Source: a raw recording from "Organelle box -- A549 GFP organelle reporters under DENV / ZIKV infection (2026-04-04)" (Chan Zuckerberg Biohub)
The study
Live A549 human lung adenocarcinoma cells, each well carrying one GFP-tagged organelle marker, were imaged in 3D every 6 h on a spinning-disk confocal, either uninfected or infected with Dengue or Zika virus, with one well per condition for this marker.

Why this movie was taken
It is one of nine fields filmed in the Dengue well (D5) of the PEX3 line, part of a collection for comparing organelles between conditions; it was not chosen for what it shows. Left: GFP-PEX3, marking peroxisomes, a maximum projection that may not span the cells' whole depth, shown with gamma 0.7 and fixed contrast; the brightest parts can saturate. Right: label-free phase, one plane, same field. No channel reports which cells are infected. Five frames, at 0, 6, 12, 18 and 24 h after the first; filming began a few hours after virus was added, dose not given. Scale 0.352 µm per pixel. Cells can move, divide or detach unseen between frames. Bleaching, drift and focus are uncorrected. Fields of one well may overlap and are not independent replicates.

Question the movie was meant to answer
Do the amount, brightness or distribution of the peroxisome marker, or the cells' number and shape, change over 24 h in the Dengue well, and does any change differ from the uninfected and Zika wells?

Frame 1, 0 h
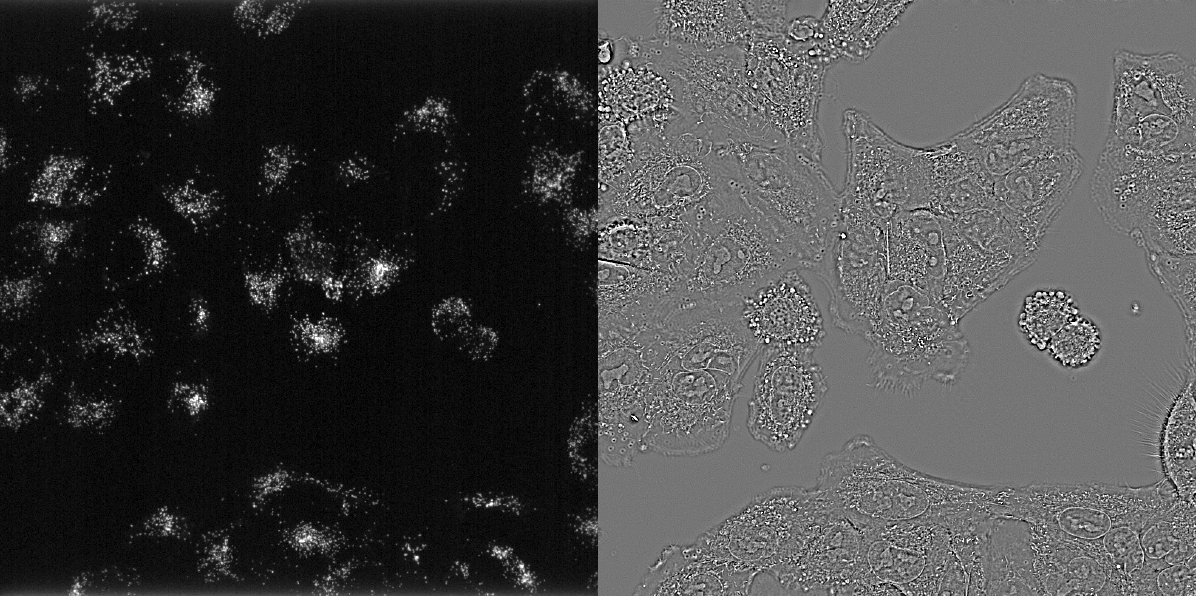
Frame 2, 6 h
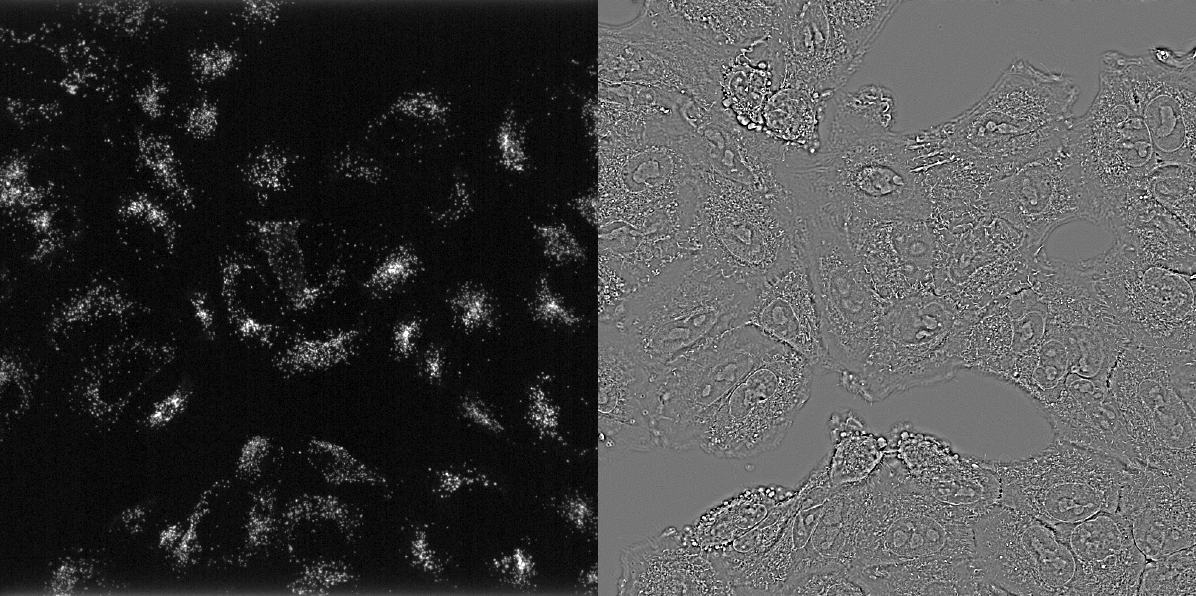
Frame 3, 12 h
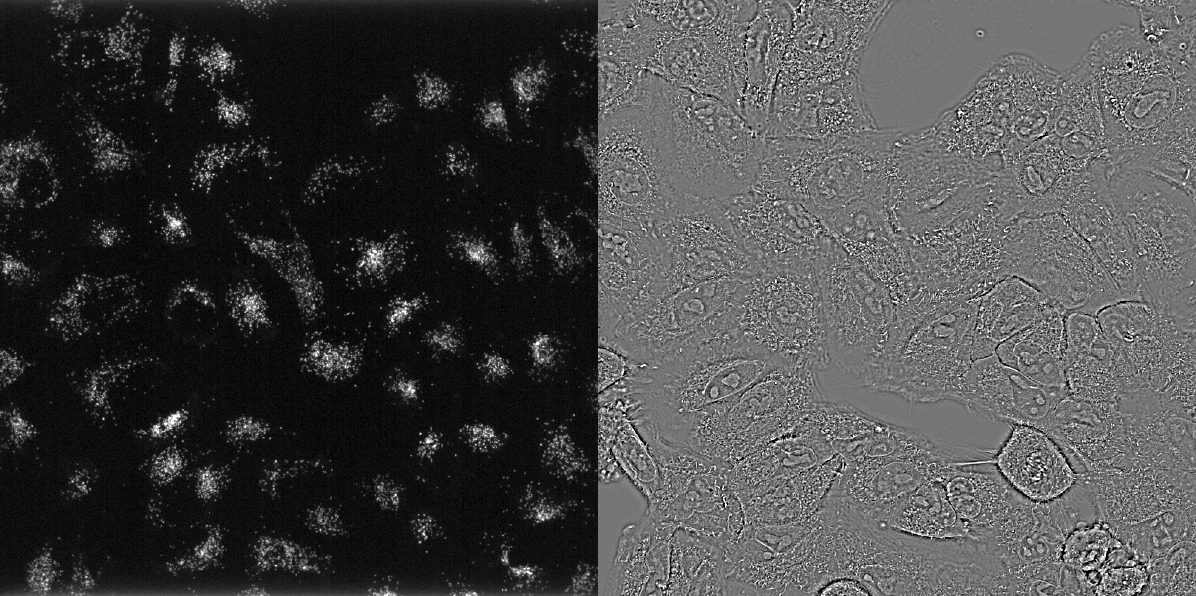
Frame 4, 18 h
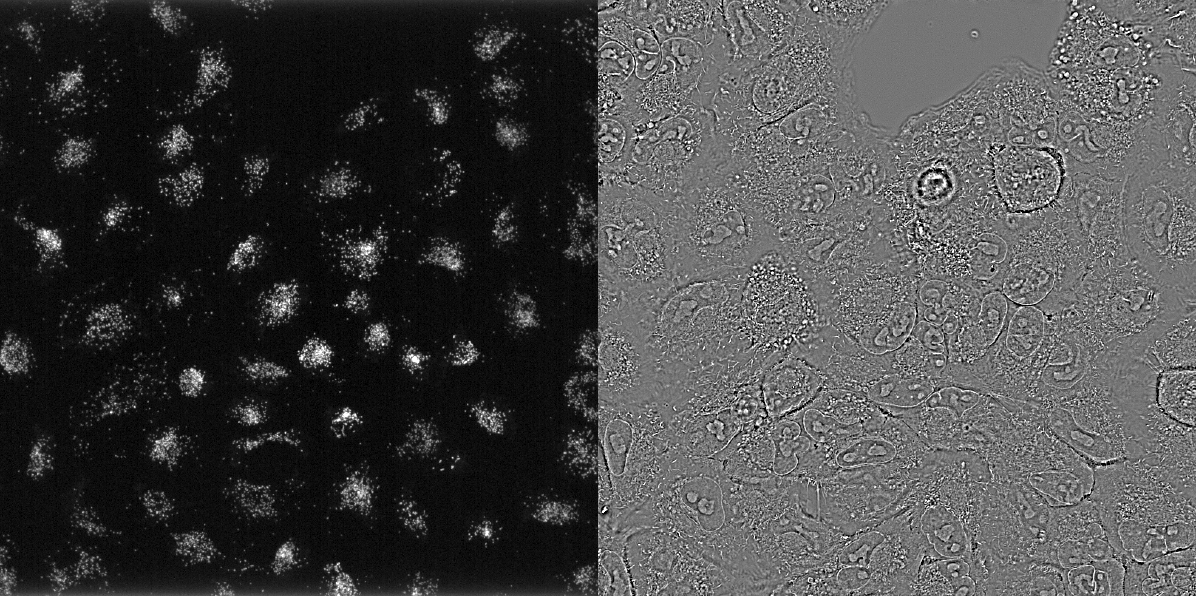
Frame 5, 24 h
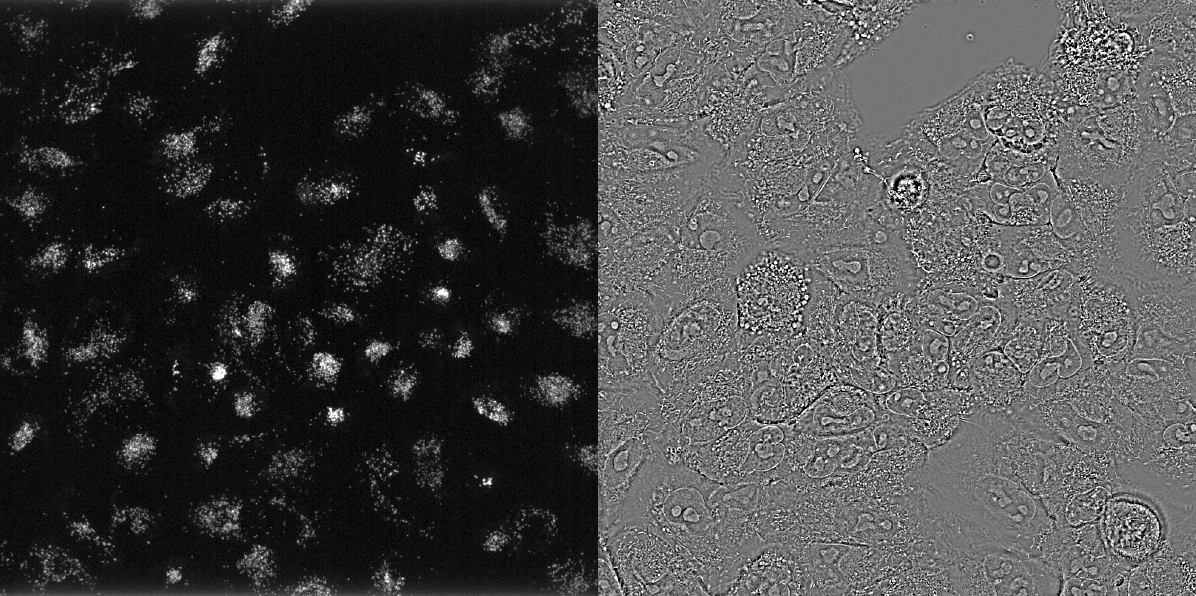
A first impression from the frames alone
Round, sharp-edged PEX3 discs and a curled cluster seem to give way to tiny, intense clumps within 6 h. Seen: at 18 h several small neighbouring cells carry nearly circular PEX3 clusters with abrupt edges, and one cell carries a curled cluster with a darker middle. At 24 h two very tight, intense clumps lie close to where the left-hand disc and the curled cluster were, while a central disc persists almost unchanged. Cell identity across 6 h is inferred. The clumps could be peroxisomes packed at the centrosome, PEX3-driven aggregation before pexophagy, or a filament cage enclosing them. Gradual crowding alone does not readily explain why only some neighbours collapse. The abrupt edge could mean that something confines the organelles. Bright clusters also occur in uninfected fields, so this is not evidence for dengue.

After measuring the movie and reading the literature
Two tight peroxisome clumps; collapse not shown
At the last time point two cells carry unusually small, bright clumps of peroxisomes, but frames six hours apart cannot prove that these formed by collapse of the looser clusters seen nearby before, and no cause, dengue included, was tested.

What would decide this, following the same cells through the six-hour gap, cannot be done with these frames. Cell area and height, the centrosome and autophagy were not measured either, so identity and cause are untested.

In these A549 cells, infected or not, peroxisomes often gather in a compact cluster beside the nucleus. The first reader saw discs and a curled cluster at 18 h and two small intense clumps near them at 24 h. The shapes are there. Half of the signal lies within 3.04 µm in the left disc and 2.77 µm in the curled cluster, against 2.06 and 1.96 µm in the clumps; fixed apertures give the same. Both clumps are in the smallest 1% of 991 cluster-frames from six movies. A central disc persists, 3.53 to 3.34 µm. If the pairs are right, projected signal changed by only -6% and -14%, which gives no support to large-scale loss.

The strongest count for a change is that, of 50 permissively paired clusters that were already compact, 2 tightened by more than 28%, and they are these two; 11 loosened as much. The uninfected fields supply only 8 such pairs, too few to be a control. Among all 255 pairs, 23 tightened and 22 loosened, so variation in both directions is usual.

Identity is weak for the left pair: a random point has a cluster of similar total as close by in 11% of cases, and no cell outline matches. For the right pair the chance is 2%, and a lobed nucleus lies beside the cluster both times. The pairs were chosen by eye, which flatters these figures. A tight bright cluster already stood among the discs at 18 h, and its nearest neighbours at 24 h are looser.

Abrupt edges do not require a cage: the discs' values lie between the 6th and 27th percentile. Tight clusters are commonest here (11 of 201) and in one Zika field (6 of 99), but two other Dengue fields (1 of 212, 3 of 189) resemble the uninfected ones (3 of 290), with one well per condition; no virus effect follows. Crowding is unsatisfactory too.

The maximum projection could make peroxisomes stacked in a tall cell look like a small clump; saturation would not shrink the measured radius (inference).

The likeliest reading is the tight tail of ordinary clusters, about 60%. The nearest paper opened, a review (PMC7966214), describes clustering after motor, PEX14 or PEX3 perturbation; what is left as new is possible further tightening in single cells. No paper accompanies the data.

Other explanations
These overlap and need not sum to 1. 
(1) No change within one cell: clumps in different or newly divided cells. FOR: unseen migration; chance match with similar total 11% for the left pair; left cell outline not matched. AGAINST: 2% for the right pair, whose nucleus looks consistent; the pairs were picked by eye, so these chances are understated. About 40% left, 20% right. 
(2) Active inward packing in particular cells. FOR: little apparent loss of signal, rare from a compact start (2 of 50). AGAINST: two unproven pairs, no motor or microtubule readout. About 15%. 
(3) PEX3-driven aggregation and pexophagy. FOR: PEX3 overexpression clusters peroxisomes and triggers pexophagy. AGAINST: no large loss of signal, expression level unknown, no autophagy marker. About 8%; untested. 
(4) Filament cage. FOR: round outline. AGAINST: edges within the normal range; no marker. About 3%. 
(5) Virus effect. FOR: tight clusters commonest in one DENV and one ZIKV field. AGAINST: two other DENV fields resemble uninfected ones (1/212 and 3/189, against 3/290); one well per condition; infection not reported per cell; small though dimmer clusters already at 0 h. About 7%. 
(6) Projection or saturation artefact. A maximum projection makes peroxisomes stacked in a tall cell look like one small clump and keeps only the brightest plane, so totals are not peroxisome amounts; part of the effect could come from this (about 20% as a contributor). Saturation would make r50 too large, not too small (inference), so it does not create the small size; other clusters in the same frame stay granular, against a focus fault.

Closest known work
Nearest opened: PMC7966214 (review, passages): perinuclear clustering after loss of KIFC3 or PEX14, cytoplasmic clusters in PEX3-induced pexophagy. Same: compact peroxisome clusters. Differs: genetic perturbation. Left as new: only a possible further tightening of an already compact cluster in single cells within 6 h, on two unproven pairs. 
PMC8147788 (review, passages): PEX3 overexpression gives ubiquitinated, clustered peroxisomes and pexophagy. Differs: no loss or ubiquitin seen or measured here. 
PMC5888202 (passages): peroxisome-targeted MIRO1 shifts peroxisomes to the periphery. Differs in position and cause. 
PMC10551450 (passages): peroxisomes relocate near HCV replication complexes; clustering discussed. Differs: infected cells identified, Huh-7. 
PMC6678468 and PMC8874546 (passages): flavivirus infection or capsid lowers peroxisome number, partly in A549. Differs: number, not packing. 
PMC12238565 (abstract only): high Pex3 clusters yeast peroxisomes. 
PMC2975642 (abstract only): RhoA and actomyosin associate with peroxisomes.

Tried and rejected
Whole-frame phase registration gave no usable drift between frames 6 h apart, so drift was not corrected. Watershed marks clusters, not cells, and splits or merges rings; fixed apertures were used as a check and agree. Nearest-neighbour spacing as a stand-in for crowding predicts size poorly; cell area was not measured. My first report said the two pairs were not outliers in relative change; the size-matched test shows that this holds against all pairs but not against pairs that start compact, and I have corrected it. It also called a 0 h cluster one of the extreme kind; it is small but dim. Automatic pairing contains mismatches. The edge-width measure was noisy. A dengue-linked excess was rejected. Searches on aggresomes, vimentin cages and confinement found nothing closer.

